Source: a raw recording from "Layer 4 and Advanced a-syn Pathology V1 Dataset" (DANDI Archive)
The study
The authors inject alpha-synuclein preformed fibrils, which seed Lewy-like aggregates, into mouse primary visual cortex (V1) and image neuronal calcium there in living mice, in layer 4 at 3-6 months and at an advanced stage 11-13 months after injection.

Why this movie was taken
It is one of many recordings collected to follow neuronal activity, here in Thy1-jRGECO1a mouse 1229, 13 months after injection. The file does not say whether this mouse got fibrils or was a control. The run is labelled DG, read as drifting gratings; stimulus times are not stored. Two-photon imaging shows jRGECO1a, a red calcium indicator in excitatory neurons that brightens when they fire; it does not label aggregates. Left: fluorescence, fixed contrast. Right: same field, rise above each pixel's 30th percentile in the clip (dF/F), black 0% to white +20%; fine speckle is noise and embossed edges are tissue motion. Raw frames 851-1450 of 1500 (10 Hz), averaged in fours: 150 frames, 0-59.6 s, about 0.4 s apart. Frames were rigidly aligned (largest shift 6 px) and smoothed in time and space, so brief events are blurred; bleaching is uncorrected. Spatial scale and depth are not given; orientation may be rotated or mirrored. The excerpt was not chosen for its content.

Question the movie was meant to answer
Does fluorescence change in this V1 field during the visual stimulation run, and if so where, when and how strongly?

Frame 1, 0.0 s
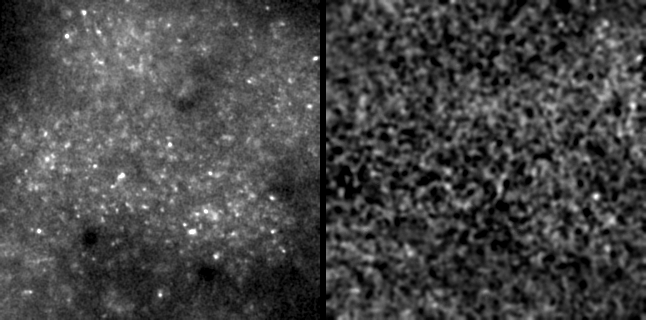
This field holds a patch of living V1 in which excitatory neurons carry jRGECO1a, a sensor that brightens as calcium enters during firing. In mouse V1, thalamic and local inputs drive these neurons, many of which prefer particular grating orientations; each spike opens voltage-gated calcium channels, and pumps and buffers clear the calcium over hundreds of milliseconds. Axons and dendrites between the cell bodies add a shared neuropil signal. The run asks whether this circuit responds to gratings 13 months after injection, when seeded synuclein pathology, if this mouse received fibrils, could have altered synapses or excitability.

At this moment the tissue shows no clear population response. Diffuse neuropil fluorescence fills most of the field, with few recognisable cell bodies, and dark round gaps that are probably vessels crossing the plane or unlabelled somata. The many small bright puncta are not evidence of firing: they could be sensor held in lysosomes, a known habit of jRGECO1a, age-related lipofuscin, or small processes. They are not labelled aggregates. The dF/F map is mostly noise, with a few compact rises toward one side of the field. Those could be active processes or slight motion of bright puncta, and only persistence or recurrence will help separate the two.

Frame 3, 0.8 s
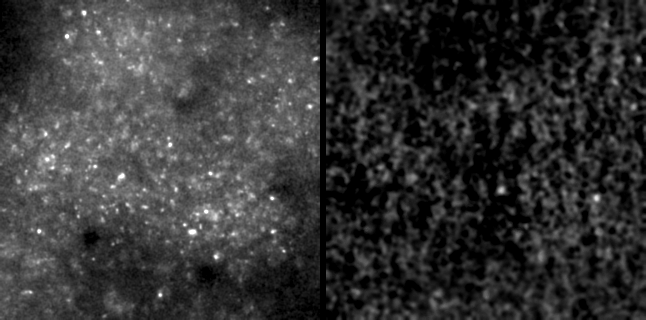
The V1 circuit still shows no clear population response: no cell body brightens, and background fluorescence falls by about 3% rather than rising, most in the upper-middle part of the field. Calcium could be clearing from neuropil after earlier activity, but a small focus shift would look similar.

The compact rises noted earlier persist for the full 0.8 s. Those near the lateral edge coincide with puncta that are already bright at baseline, some slightly off-centre, which favours small tissue displacement over firing, although sustained calcium in a bouton or dendritic segment is not excluded. A more central spot sharpens from a faint streak into a compact rise, but it too sits on a punctum bright at baseline. It may be an active bouton or spine, yet lysosomal sensor coming into sharper focus would brighten in the same way, so it is a weak candidate for a calcium transient. With stimulus times missing, none of this can be tied to a grating.

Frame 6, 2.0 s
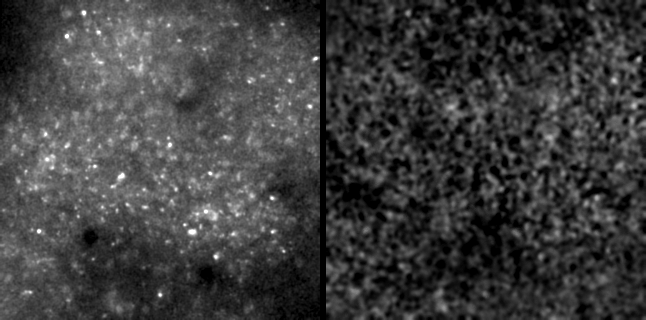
The neuropil regains signal across much of this V1 patch: background fluorescence rises by about 2% between 0.8 and 1.6 s, most clearly in the central and lateral field, then roughly holds with slight fading by 2.0 s. This reverses the earlier dip, so steady bleaching cannot explain it. Weak, shared calcium entry into many axons and dendrites, driven by visual input or a change in arousal, is one reading. A small return of focus is another, and no cell body clearly brightens to favour firing.

The central punctum dims by 1.2 s and is lost in the noise by 1.6 s. That decay is compatible with calcium clearance from a bouton or spine, but a structure already bright at rest would also fade by slipping out of focus. The lateral punctum also dims but gains a dark flank, strengthening the displacement explanation. Another punctum nearby peaks around 1.6 s and weakens slightly, so it remains ambiguous.

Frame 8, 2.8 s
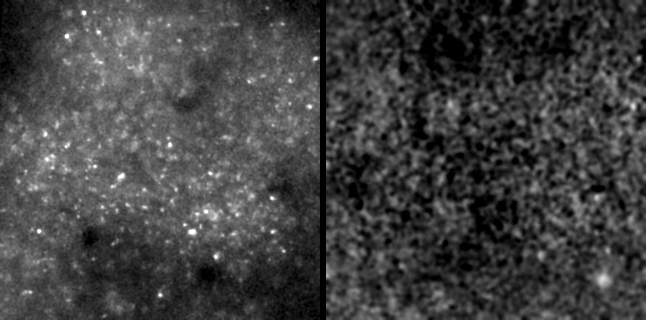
One small part of this V1 circuit now gives the clearest candidate calcium transient so far. In the dim lower lateral part of the field, a compact structure rises out of the background from 2.0 s and reaches about 18% above its surrounding neuropil at 2.4 to 2.8 s. It is rounder and broader than the speckle, has no dark flank and matches no bright baseline punctum, all of which favour calcium entry over displacement. The source is probably a weakly labelled or slightly out-of-focus cell body, or a thick dendrite, that fired a short burst. Low baseline there exaggerates the percentage, and its decay is still to be seen.

The rest of the neuropil does not follow, so this is local activity rather than a population response. A diffuse upper-central patch stays mildly raised, while neuropil just above it falls further. That opposing change could be uneven calcium clearance or a slight local focus shift.

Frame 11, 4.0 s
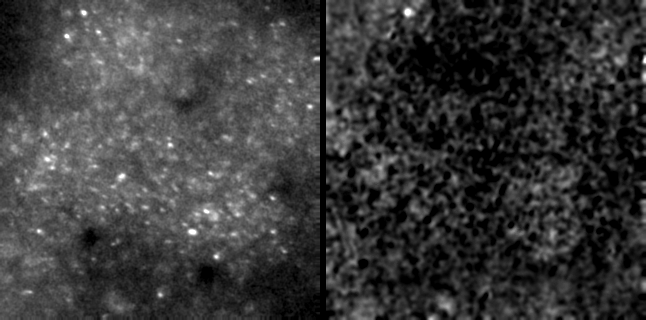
The candidate neuron or thick dendrite in the dim lower lateral field loses its signal quickly: about half remains at 3.2 s, little at 3.6 s and none by 4.0 s. Calcium pumped out and buffered after a short burst would fit this decay, which the frame averaging makes look slower than it is, so it remains the best candidate transient.

Neuropil across the field rises by a further 1 to 2% to a peak at 3.2 to 3.6 s, then drops by more than 2% at 4.0 s, leaving a faint lower-central patch. Shared synaptic input could contribute, but bright puncta smear obliquely and lose about 15% of their local contrast from 3.6 s, so brain movement or a focus shift probably shaped much of this change. The mouse may have moved, which can also raise arousal and V1 activity.

A strong rise near the upper edge builds from 3.2 s but sits almost on a bright baseline punctum, so displacement is more likely than firing. A diffuse patch at the lower edge brightens by 4.0 s and could be a soma, but needs to outlast the movement.

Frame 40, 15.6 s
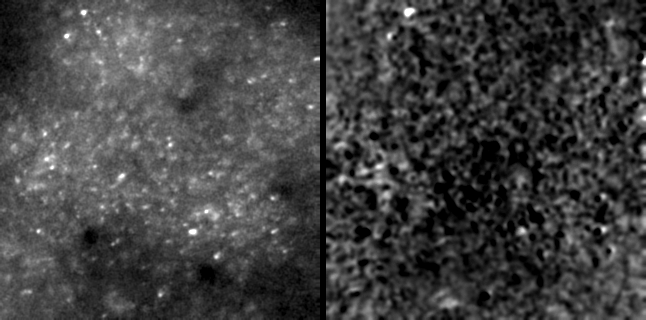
V1's shared neuropil signal begins to swing with a regular beat. After the fall from the 3.6 s peak ends near 4.8 s, almost the whole field rises together by 2 to 4% at 7.2, 11.2 and 15.6 s, with smaller peaks at 9.2 and 13.6 s. Main peaks about 4 s apart suggest synaptic drive arriving at set times, as repeated gratings would provide, although stimulus times are missing and a rhythmic arousal or motion cause is possible. No group of cell bodies brightens together. Puncta smear again at 15.6 s, so movement probably adds to the last peak.

The diffuse, soma-sized patch at the lower edge jumps about 10% above its surroundings at 4.4 s and stays raised through 15.6 s. It steps up with the rise at the upper-edge punctum, just as puncta throughout the field lose contrast. That shared onset makes a cell carried into focus by displaced tissue more likely than tonic firing. Persistent rises at the lower centre also lie on or beside puncta bright at baseline, which favours displacement. A faint round central patch at 15.6 s may be a soma, but a similar rise at about 5 s, also during disturbed tissue position, makes displacement as likely.

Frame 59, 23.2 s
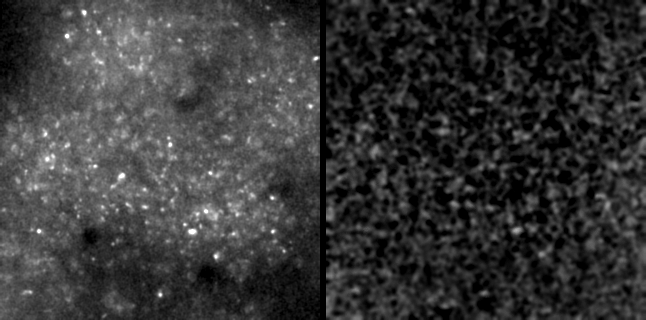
The displaced V1 tissue settles and the shared neuropil beat continues. The puncta regain their contrast by about 17 s, and the strong upper-edge and lateral rises at 15.6 s fade with that recovery, so those probably came mainly from tissue displacement. The diffuse lower-edge patch drops at the same moment, although its resting fluorescence remains, which favours a cell leaving the focal plane over calcium clearing from a cell that stopped firing.

Neuropil peaks field-wide at 19.2 s, by about 2%, and rises again by 23.2 s. That 4 s spacing matches the earlier main peaks and fits repeated shared synaptic drive. After 19.2 s the signal falls first in the centre and is low across most of the field by 22.0 s. Central puncta lose about a tenth of their contrast around 22 s, so a slight focus shift probably deepens that trough. No group of cell bodies shows a coordinated calcium rise.

One lower-central rise at 22.4 to 22.8 s fades by 23.2 s. It lies on a punctum already bright at baseline, so a small focus change is more likely than a calcium transient.

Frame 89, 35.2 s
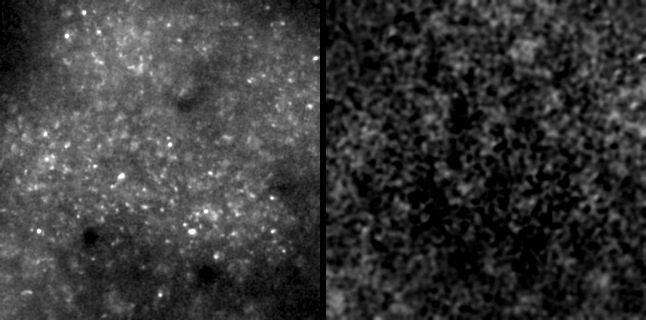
The lower lateral neuron or thick dendrite that fired near 2.8 s brightens again. At 35.2 s a compact rise of about 10% above its surroundings appears in the same place, without a bright punctum or dark flank. A return at one site, both times close to a field-wide neuropil peak, strengthens the calcium-transient reading. The 32.4 s gap is about eight of the 4 s beats, as an orientation-tuned cell meeting its preferred grating again might show, but that is a guess from two events.

Shared neuropil peaks at 27.2, 30.4 and 35.2 s, with swings of 3 to 4.5%. In the last trough the neuropil dims first in the centre at 31.6 s, then in the upper and lateral field, and recovers centre-first by 34.4 s; by 35.2 s the periphery is raised while the lower centre has dimmed again. A spreading change in synaptic drive could produce this sequence. Central puncta also lose contrast near 32.8 s and regain it at 34.0 s, so a focus shift across a curved image plane probably contributes.

Two compact rises, lateral at 31.2 s and lower-central at 32.8 to 33.2 s, coincide with puncta bright at baseline and more likely reflect focus. A diffuse, soma-sized upper-central patch builds from 34.4 to 35.2 s without a bright punctum; it is probably a slightly out-of-focus neuron accumulating calcium.

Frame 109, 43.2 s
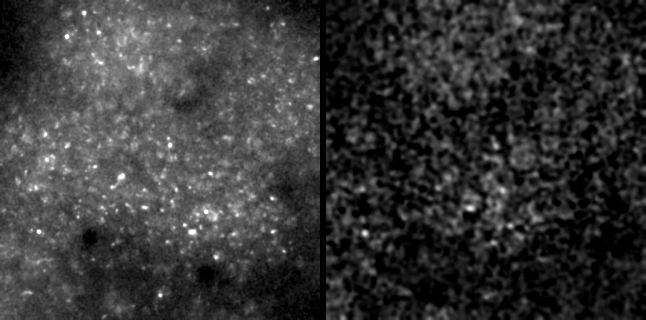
V1's neuropil keeps its shared beat and passes through a deep trough. Signal is low at 36.4 s, recovers around 38.0 s, and at 39.6 s rises briefly in the lower half while the upper and lateral neuropil is already falling. Nearly the whole field is dark by 40.8 s, about 4% below the 39.6 s level. The lower centre recovers first at 41.2 to 41.6 s, then the upper field at 42.4 to 43.2 s, when the next field-wide peak arrives. The 35.2, 39.6 and 43.2 s peaks stay close to a 4 s spacing, which favours repeated synaptic drive, though focus drift or blood absorption could shape the centre-first recovery.

The lower lateral source that brightened at 35.2 s is back at baseline by 36.0 s, a quick decay compatible with calcium clearance. The upper-central patch has also faded by 36.0 s, returns weakly around 38.4 s at about 4% above its surroundings, and is gone again by 39.6 s. It may be a neuron with small repeated calcium rises, but refocusing would also fit.

A round, soma-sized patch strengthens in the centre from 42.4 to 43.2 s without a bright punctum. It is only about 3% above its surroundings, so it is at best a weak candidate neuron. The strongest compact rises lie on bright puncta and some persist through the trough, favouring displacement or focus change over firing.

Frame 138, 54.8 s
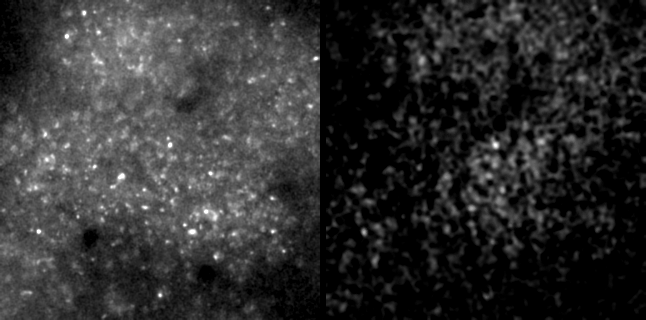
V1's neuropil makes one more field-wide swing and then a rise confined to the centre. The whole field peaks at 47.2 to 47.6 s and falls by about 4% at 48.8 s. The peak keeps the 4 s beat, but puncta lose about 14% of their contrast at the same time, so a tissue shift probably adds to it. From 52.0 s the centre forms a distinct broad patch, only about 1 to 2% above its 51.2 s level, and holds it through 54.8 s. The surrounding neuropil stays low or dims further, and the upper field recovers only by 54.4 to 54.8 s.

Localised synaptic drive to many axons and dendrites could hold the centre up for almost 3 s, as a grating might, but no stimulus time links them. Bright puncta inside the patch are also sharper than usual during this rise, so improved focus there probably contributes.

No group of somata clearly brightens. The round central patch seen at 43.2 s fades by 44.8 s and then fluctuates between nothing and about 3% above its surroundings, too weak to call firing. The strongest compact rises at 54.4 s lie on bright baseline puncta, so firing is not established there either.

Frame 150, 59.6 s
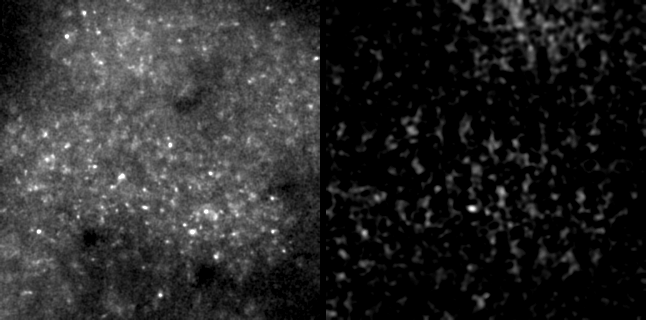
V1's shared neuropil signal goes through one more full swing of a few percent. The fall starts in the centre, which is dark by 55.6 s while the upper edge is still raised, and reaches nearly the whole field by 56.4 s. Signal returns in the centre from 57.2 s, peaks there at 58.0 s, then fades as the upper field rises at 58.8 s, leaving mainly the upper edge raised at 59.6 s.

Centre-then-upper order in both fall and recovery could reflect synaptic drive moving through the local circuit. However, puncta bright at baseline, probably not reporting firing, rise with the central patch at 58.0 s, so a focus shift probably shapes the central part of this swing. One lower punctum stays raised from 57.2 s after the surrounding neuropil fades, again favouring displacement. The last frame's coarser texture is partly noise.

The excerpt ends with a recurring beat: over its fifteen 4 s cycles the neuropil rises and falls by about 1% either side of its mean, mostly in step. Puncta contrast explains little of it, so focus is not its main cause. Gratings shown at a fixed interval are the likeliest source, because neuropil follows gratings more reliably than neighbouring cells in layer 2/3 of mouse V1 [PMC5519560]. Without stimulus times, and with stray screen light or stimulus-linked arousal still possible, a grating response is suggested but not proved.

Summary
In mouse V1, thalamic and local synapses drive excitatory neurons. Their spikes admit calcium, which brightens jRGECO1a until pumps and buffers clear it. Here most signal comes from neuropil, with few recognisable somata.

The main change is a shared neuropil beat. Much of the field rises and falls together every 4 s or so, by about 1% either side of its mean, with single swings of 2 to 5% (peaks near 3.6, 7.2, 11.2, 15.6, 19.2, 23.2, 27.2, 30.4, 35.2, 39.6, 43.2, 47.6, 54.8 and 58 s). The clearest local transient arises in the dim lower lateral field at 2.4-2.8 s, about 18% above its surroundings, and is gone by 4.0 s. It returns at the same site at 35.2 s, at about 10%, as expected if one weakly labelled neuron or thick dendrite fired twice. From about 4 to 17 s the tissue is displaced: puncta lose contrast, and the upper-edge and lower-edge rises come and go with that displacement, so they are probably not tonic firing. A shorter disturbance follows at 47-49 s. Soma-sized patches at 35.2 and 43.2 s are weak candidates. Mean fluorescence drifts down by about 3%, compatible with bleaching or focus drift, so the dark final frame does not demonstrate reduced firing.

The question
Yes, fluorescence changes, and its timing points to the stimulus without proving it. The 4 s beat spans the field and is not explained by focus, since puncta contrast follows it poorly. Four other grating runs, two of them from this mouse, carry a beat of about 4 s (weakest in one), peaking within about 0.7 s of the same phase counted from the start of the run. The one spontaneous run examined, from another mouse, shows no such locking. That is what gratings shown at a fixed interval would produce, and neuropil in mouse V1 layer 2/3 follows gratings more reliably than nearby cells [PMC5519560]. Screen light reaching the detector is not fully excluded, although here most of the beat scales with resting fluorescence; stimulus-linked arousal is also possible. Locally, one source reaches about 18% at 2.8 s and recurs at 35.2 s. Strong rises at 15.6 s, at the upper edge and lateral margin, are probably displacement. No group of somata brightens together, but averaging, noise and the few resolved somata could hide weak or brief responses. Orientation preference cannot be read without stimulus times, and one mouse of unknown treatment cannot show an effect of fibrils.

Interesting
1. The 4 s neuropil beat. Confidence is high that it occurs, moderate that it is locked to the stimulus, and low to moderate that it is purely synaptic calcium. Logged stimulus times, a run with the screen covered, pupil and running records, and a calcium-insensitive reference fluorophore would separate neuronal drive from light leak, arousal and haemodynamics.

2. The recurring lower lateral source. Its two transients are 32.4 s apart, about eight beats, as a tuned cell meeting its preferred direction again might show. Confidence is fairly high that they are calcium transients, low that they are orientation-tuned. More repeats with known directions would test this.

3. Bright puncta persist throughout and are more conspicuous than somata. jRGECO1a accumulates in lysosomes in Thy1 lines [PMC6181368]; age-related lipofuscin and some boutons could add to them. Confidence is moderate that most do not report firing, but low about their identity. Spectral imaging, unlabelled age-matched mice and LAMP1 staining would help.

4. The displacement from about 4 to 17 s ends abruptly, suggesting a posture change or movement bout that may also alter V1 arousal. Confidence is high for displacement and low for its behavioural cause. Behavioural video and volumetric imaging could test both.

